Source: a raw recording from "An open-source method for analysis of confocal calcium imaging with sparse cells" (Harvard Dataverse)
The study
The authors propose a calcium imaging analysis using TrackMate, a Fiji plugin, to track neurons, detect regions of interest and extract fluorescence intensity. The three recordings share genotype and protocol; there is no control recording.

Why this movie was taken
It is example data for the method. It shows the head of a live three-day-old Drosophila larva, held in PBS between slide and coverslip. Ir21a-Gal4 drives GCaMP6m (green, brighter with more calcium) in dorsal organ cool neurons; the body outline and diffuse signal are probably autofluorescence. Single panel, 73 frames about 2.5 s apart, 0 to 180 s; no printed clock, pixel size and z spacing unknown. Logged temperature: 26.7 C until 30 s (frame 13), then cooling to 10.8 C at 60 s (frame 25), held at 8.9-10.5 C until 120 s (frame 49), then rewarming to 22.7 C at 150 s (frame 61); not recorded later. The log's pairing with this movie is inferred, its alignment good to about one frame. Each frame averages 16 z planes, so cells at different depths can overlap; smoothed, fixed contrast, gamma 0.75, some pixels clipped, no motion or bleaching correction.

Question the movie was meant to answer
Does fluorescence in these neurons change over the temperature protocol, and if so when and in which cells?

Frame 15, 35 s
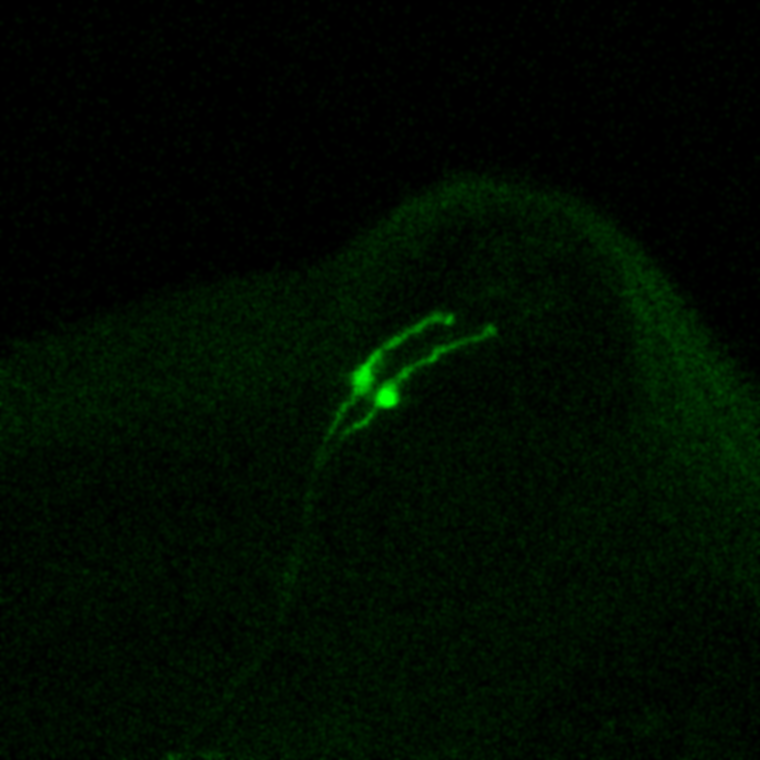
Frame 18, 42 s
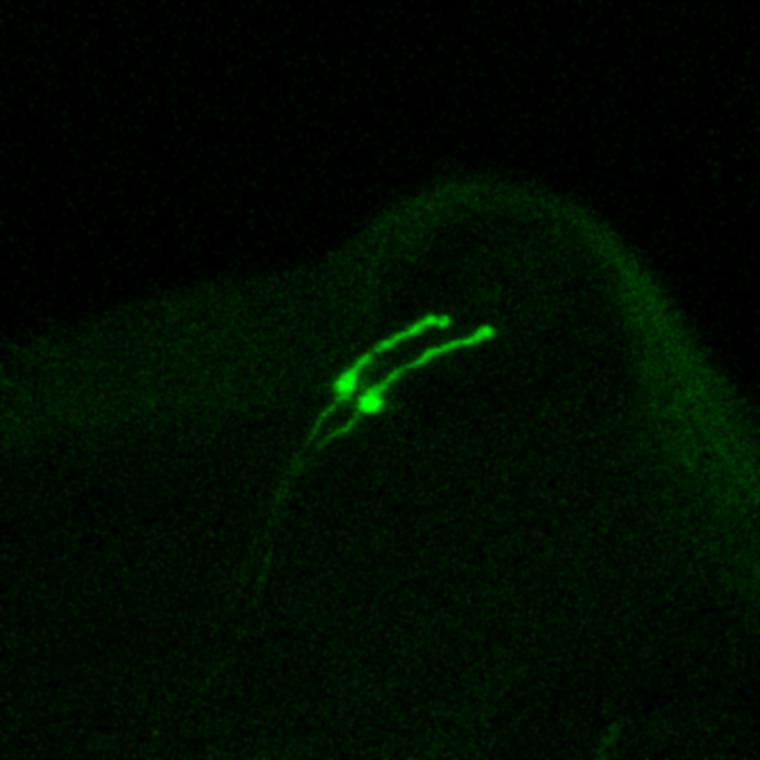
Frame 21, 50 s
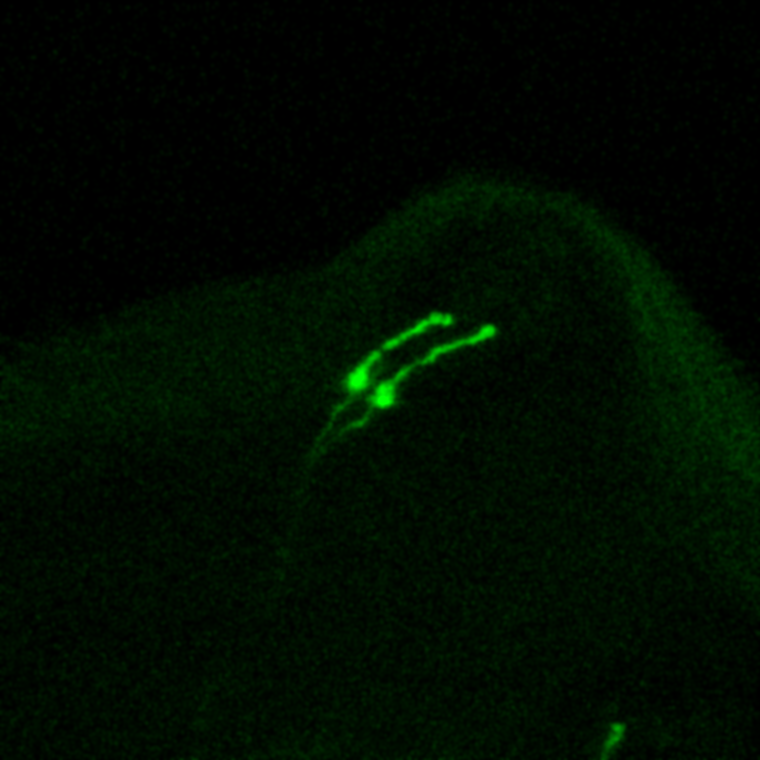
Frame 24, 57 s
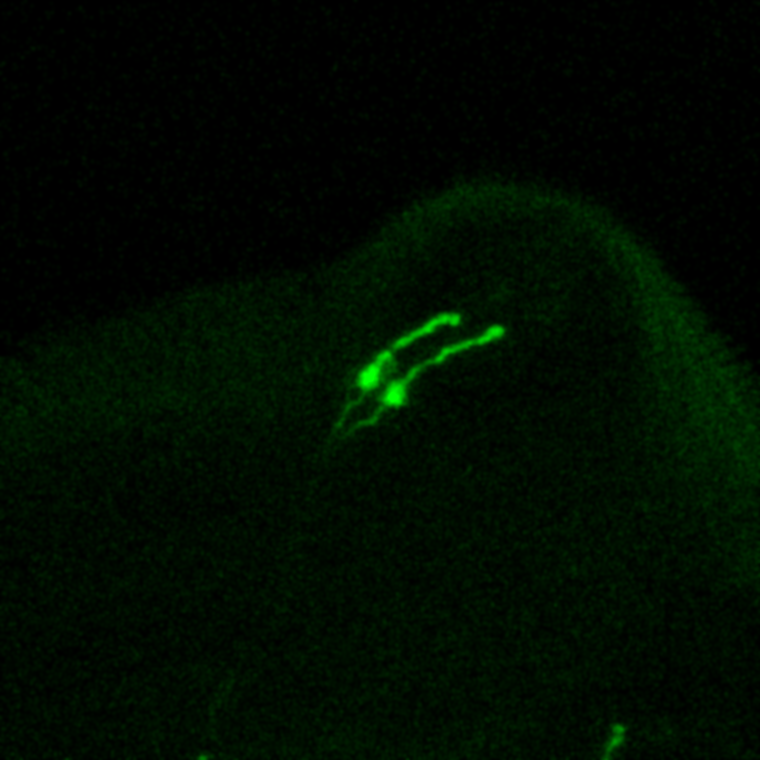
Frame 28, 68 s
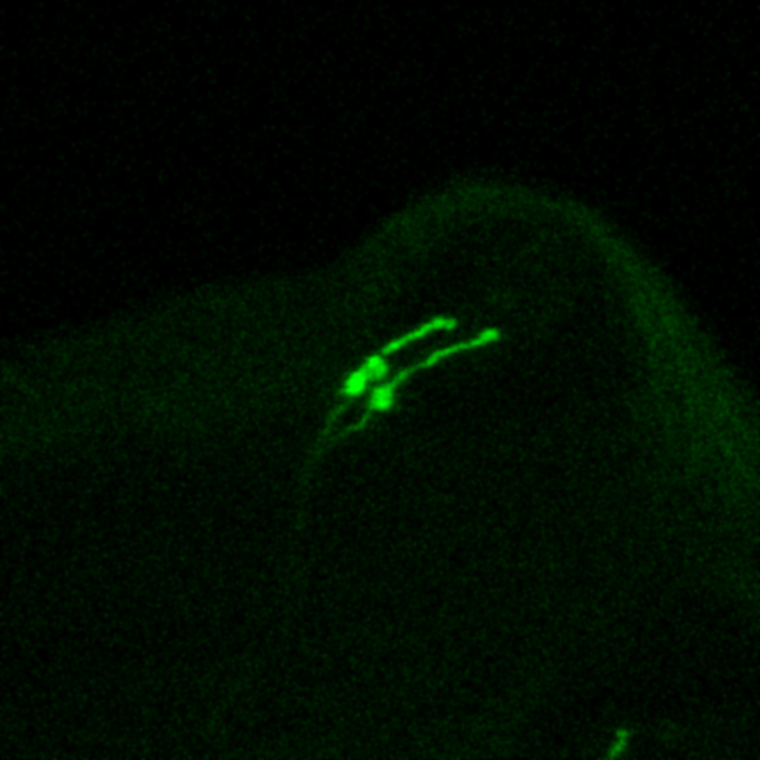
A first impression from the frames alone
Both endings of the upper dendrite track light up early while one of the two upper cell bodies is still dim. Seen: the upper track ends in two small adjoining spots, and both are bright from 35-40 s. The forward upper body stays dim until about 55 s. From about 50 to 65 s the upper track also has a thin or dim stretch near the forward body, although the dendrite farther forward is bright. Inference: if the two spots are the endings of two bundled dendrites, as the notes propose, the late cell's ending may respond some 20 s before its soma. This would be the opposite order to the lower cell, and could mean that transduction is on time but the signal fails to invade or fire the soma. Alternatively, both spots belong to the rear cell as a branched or lobed bulb, and the evidence from the two endings for bundled dendrites weakens. The notes use the two spots to count cells but do not address this conflict in timing.

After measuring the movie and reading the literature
Early dendrite glow probably belongs to neighbouring cell
In one fly larva's cold-sensing organ, a dendrite with two bright end spots lights up about 20-30 s before the cell body beside it, but the early light most likely comes from a faster neighbouring cell with a two-lobed ending, and later light along the same track rises together with the slow cell body.

First, what could not be done: no z planes and no single-cell label are available, so which cell owns which end spot is inferred. Everything about the late cell rests on one cell in one cooling event; 0 of 2 other movies show a late-lighting body.

What the first reader saw is right. Both end spots and the shaft of the upper dendrite reach half-maximum at 37.5 s, with the lower dendrite. The forward body stays near baseline until about 55 s and reaches half-maximum at 67.5 s. The thin stretch is also real, but it is present from frame 15 and has a counterpart on the lower dendrite, so it does not show failed spread.

Does the slow cell's ending lead its soma? Two spots need not mean two cells. In temphold_3, 2 of 2 dendrites have two end spots (one clear, one less clean), and electron microscopy describes a lamellated bulb beside a second swelling. When the forward body finally lights, the upper track brightens a second time. Proximal spot and shaft rise to 1.11 and 1.20-1.33 times their early values while the distal spot falls to 0.74 and the lower shaft to 0.82. Tracking each spot separately agrees (1.10 and 0.76), and using the lower dendrite as reference gives excess signal in proximal spot and shaft that follows the body (r 0.92-0.97), and none in the distal spot (-0.08). Half-rise is at frames 28-29 for the dendrite and 28 for the body.

The simplest reading is that the early two-spot dendrite is mainly the rear, fast cell's, and that the slow cell's dendrite is bundled beside it and brightens with its soma. Position and timing fit the published B-type cell, though identity and the cause of its delay are untested.

Several measurements go the other way. The step between spots is gradual, and a window between them gives 1.05 after re-alignment. The proximal/distal ratio already rises from 0.75 to 1.10 early. A free two-component fit did not isolate a purely late component. The excess vanishes slightly before the body dims. An early partial response of the slow ending therefore remains possible. My earlier use of temphold_4 is withdrawn: the spot missed the body.

Averaging 16 planes is what merges the two dendrites and so creates the apparent conflict. A depth or tilt change could give part of the late gradient; clipping could not, beyond 2-3 samples in frames 33-35. The source preprint was not found. Slow anterior cell and divided bulb are both in print (PMC11459462, PMC12169854); only the dendrite timing in one cell is added.

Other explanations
1. Late cell's own ending responds at 35-40 s and its soma only at 55-67 s (first reader's main reading): about 12%. For: early rise of proximal/distal ratio (0.75 to 1.10); the fit's early component. Against: a second rise of spot and shaft coincides with the soma; divided endings are seen on 2 of 2 dendrites in temphold_3; the lower track also gains shaft over tip early (0.48 to 0.55). It cannot be ruled out that the ending was partly active early and then rose again.
2. Depth or tilt change moves the distal spot out of, and the forward body and shaft into, the sampled planes: about 8%. For: drift, frame 38 motion, distal spot falls, gradual gradient. Against: forward body visible at baseline; registration shifts only a few px at frames 24-30; lower dendrite falls.
3. Rear cell alone changes its tip-to-shaft ratio, or light spreads from the forward soma: about 5%. Against: the proximal spot is about 75 px from the soma along the path; lower dendrite does not do this.
4. Clipping: rejected for dendrites. In frames 15-50 the lower one peaks at 0.89; the upper one reaches 0.98 or more in only 2-3 samples of frames 33-35, which would slightly underestimate the late rise. Soma clipping does prevent use of rear-soma kinetics.

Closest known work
Nearest: PMC11459462 (opened): same line and lab; two A-type and one B-type cool cell; B most anterior, tends to have shorter dendrites, slower. Same: a late forward body. Differs: no dendrite timing in the passages read.
PMC12169854 (opened): EM of DO sensilla p3, p5, p6; lamellated bulb plus swollen inner segment; the confocal bulb 'seems to be divided (Ni et al., 2016)'. Same: two adjoining spots on one dendrite. Differs: no calcium.
PMC4851551 (opened): three DOCCs with dendritic bulbs, GCaMP6m cooling responses; no A/B or dendrite timing in the passages read.
PMC8055001 (opened): same line and age, 60 s cold hold; S4 Fig caption pools cells.
PMC9701816 (opened): passages found do not time dendrites. PMC10641456 (opened): keyword search found no match.
Klein 2015 and Hernandez-Nunez 2021 not opened.
Left as new: only the measurement, in one cell, that extra dendrite signal rises with the late soma.

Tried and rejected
ROI on the forward body over the track: rejected, rear dendrite passes there. Rear-soma kinetics: clipped. Frame 38's apparent two strands: motion and a doubled rear body, not used. Two-component NMF, 5 seeds: correlation with the body 0.80-0.87, low weight at the tip (0.15-0.30 against 1.0-1.25), but non-unique and not zero early, so not decisive. Lag analysis of the excess: broad maximum at lags -2 to +2 frames, cannot order dendrite and soma within about 5 s. temphold_4 forward-body spot: misplaced, withdrawn. Literature search on delayed soma in insect thermoreceptors: nothing relevant.

